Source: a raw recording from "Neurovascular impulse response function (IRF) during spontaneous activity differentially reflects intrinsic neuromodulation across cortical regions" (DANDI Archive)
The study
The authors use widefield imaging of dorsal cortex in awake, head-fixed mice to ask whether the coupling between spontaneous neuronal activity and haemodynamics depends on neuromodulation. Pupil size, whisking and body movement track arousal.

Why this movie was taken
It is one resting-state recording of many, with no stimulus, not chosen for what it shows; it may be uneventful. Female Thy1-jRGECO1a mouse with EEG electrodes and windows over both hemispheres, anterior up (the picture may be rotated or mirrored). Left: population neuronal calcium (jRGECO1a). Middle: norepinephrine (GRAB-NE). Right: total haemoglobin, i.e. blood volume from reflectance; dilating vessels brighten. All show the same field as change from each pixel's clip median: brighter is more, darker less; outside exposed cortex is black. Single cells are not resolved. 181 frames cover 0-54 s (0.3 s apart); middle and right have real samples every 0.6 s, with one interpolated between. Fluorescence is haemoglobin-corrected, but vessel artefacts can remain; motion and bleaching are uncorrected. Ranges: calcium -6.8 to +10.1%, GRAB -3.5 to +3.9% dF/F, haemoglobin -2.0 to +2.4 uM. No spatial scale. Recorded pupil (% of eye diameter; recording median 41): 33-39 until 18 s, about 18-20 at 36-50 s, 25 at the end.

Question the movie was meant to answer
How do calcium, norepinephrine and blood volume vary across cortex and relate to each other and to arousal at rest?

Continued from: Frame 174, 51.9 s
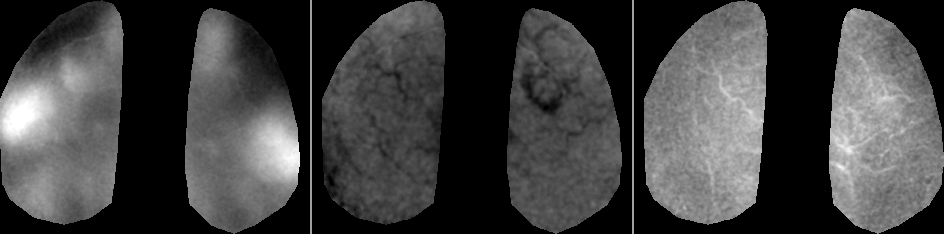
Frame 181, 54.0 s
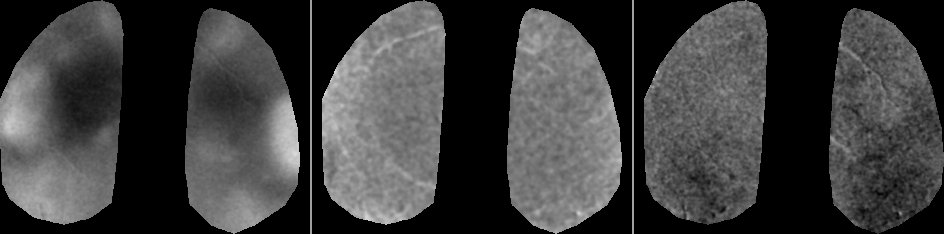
Arousal begins to recover, with the pupil at about 25% by the end, but norepinephrine shows no clear sustained rise with it. GRAB-NE climbs from its 51.6 s low to just below its median at 52.8 s, slips back at 53.4 s, and is only slightly above its median at 54.0 s, below its early level. The first climb coincides with blood dropping from its 51.0-51.6 s peak, and during the small 52.8 s bump blood stays modestly raised, so simple opposite-sign contamination does not explain every step. The second climb, at 54.0 s, comes as blood falls, deepest in posterior and right cortex; whether release, constriction or residual haemoglobin signal links them cannot be told, and the flickering oblique vessels indicate movement.

Local coupling is weak here: the bilateral lateral burst ends by 52.2 s, and no distinct lateral blood patch appears about 1 s later. The earlier branching-vessel filling fades by 52.8 s. Posterior neuronal quiet at 52.8 s, strongest on the left, may add to the posterior blood loss.

Neurons still alternate as at low arousal: medial and central cortex quietens by 53.4 s, paired anterolateral foci fire at 53.7 s, then lateral neurons activate on both sides while central-medial cortex falls deeply silent, most on the left, probably through shared inhibition.

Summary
Excitatory neurons across the dorsal cortex fire in shared, roughly mirror-symmetric patterns, probably through callosal and thalamic links, and their activity helps set arteriolar tone. Early on, with the pupil at 33-39%, calcium moved between lateral, medial and anterolateral cortex, and local blood volume followed by about 0.6-1.2 s (2.4 to 3.0 s medially; 13.2 to 14.1 s). Firing raised local blood and silence lowered it (19.8 to 21.0 s). Some bursts, such as left lateral at 9.9 s, had no clear vascular answer.

From about 32 s, neurons visibly alternated between deep silence and strong bursts (33.0-33.9, 42.6-43.5, 44.7-45.9, 50.1-51.9 s), and cortex-wide calcium swings grew by about two thirds. The pupil was about 18-20% at 36-50 s, so this probably reflects low arousal. Branching vessels filled near 33.9, 37.2, 39.0 and 51.0 s, and the largest vascular swing ran from a peak at 47.4 s to a low at 48.6 s, although vascular swings overall grew much less than the neuronal ones. GRAB-NE fluctuated opposite to blood and also drifted down by about 1.6% as the pupil shrank.

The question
The movie answers this partly. Calcium varies most by region, while GRAB-NE and blood are mostly hemisphere-wide with local patches on top. After the hemisphere-wide signal is removed, blood follows local calcium at 0.6-1.2 s with similar strength before 18 s and after 36 s (correlation about 0.54-0.64 and 0.63-0.68), so local coupling does not obviously change with arousal. The hemisphere-wide blood change per unit calcium, in contrast, roughly halves late on. That fits work in which a global blood component, separate from local responses, tracks pupil size [PMC4922613], but one pupil decline cannot show that arousal is the cause.

GRAB-NE and blood oppose each other almost simultaneously (correlation about -0.7; 23.4, 48.6 s). GRAB-NE does not lead; in the middle and late thirds blood, if anything, moves first, and locally GRAB-NE trails it by up to 0.6 s. That order does not favour norepinephrine driving the fast constriction, although norepinephrine can contract vascular smooth muscle [PMC12516802]. Vessel patterns point to residual haemoglobin signal, yet in one other mouse a mutant sensor did not oppose blood across cortex, so contamination is not established as the whole cause. The slow GRAB-NE decline fits lower arousal but also bleaching, and it did not reverse when the pupil reached 25%.

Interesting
First, the hemispheres' vessels swing unequally for similar neuronal activity. Left blood swings are about 0.5-0.6 of the right in lateral areas but about 0.85 medially, where equal bursts at 50.1 s gave equal rises of about 2 uM. A second recording of this mouse shows a milder left deficit. Arteriolar reactivity could differ, but so could window quality or implanted electrodes. I am fairly sure of the asymmetry, not its cause. Stimulating both sides equally, or a CO2 challenge, across mice would test it.

Second, anterolateral and lateral-central cortex often alternate, one firing as the other falls silent (26.1, 33.3, 53.7-54.0 s). This could be competing networks or a travelling slow wave, and 0.3 s sampling may alias a faster rhythm. I am fairly sure of the pattern, less of the mechanism. Faster imaging with the EEG, followed by silencing one region, could separate them.

Third, neuronal swings grow strongly at low arousal while vascular swings grow little. In head-fixed mice, true NREM sleep brings larger blood-volume changes and stronger neural-vascular coherence [PMC7758068], so this mouse may be drowsy rather than asleep, or 54 s may be too short to tell. My confidence is low, from one clip. Comparing many pupil- and EEG-defined epochs, with a ligand-insensitive GRAB control and locus coeruleus silencing, would test whether norepinephrine sets the hemisphere-wide gain.

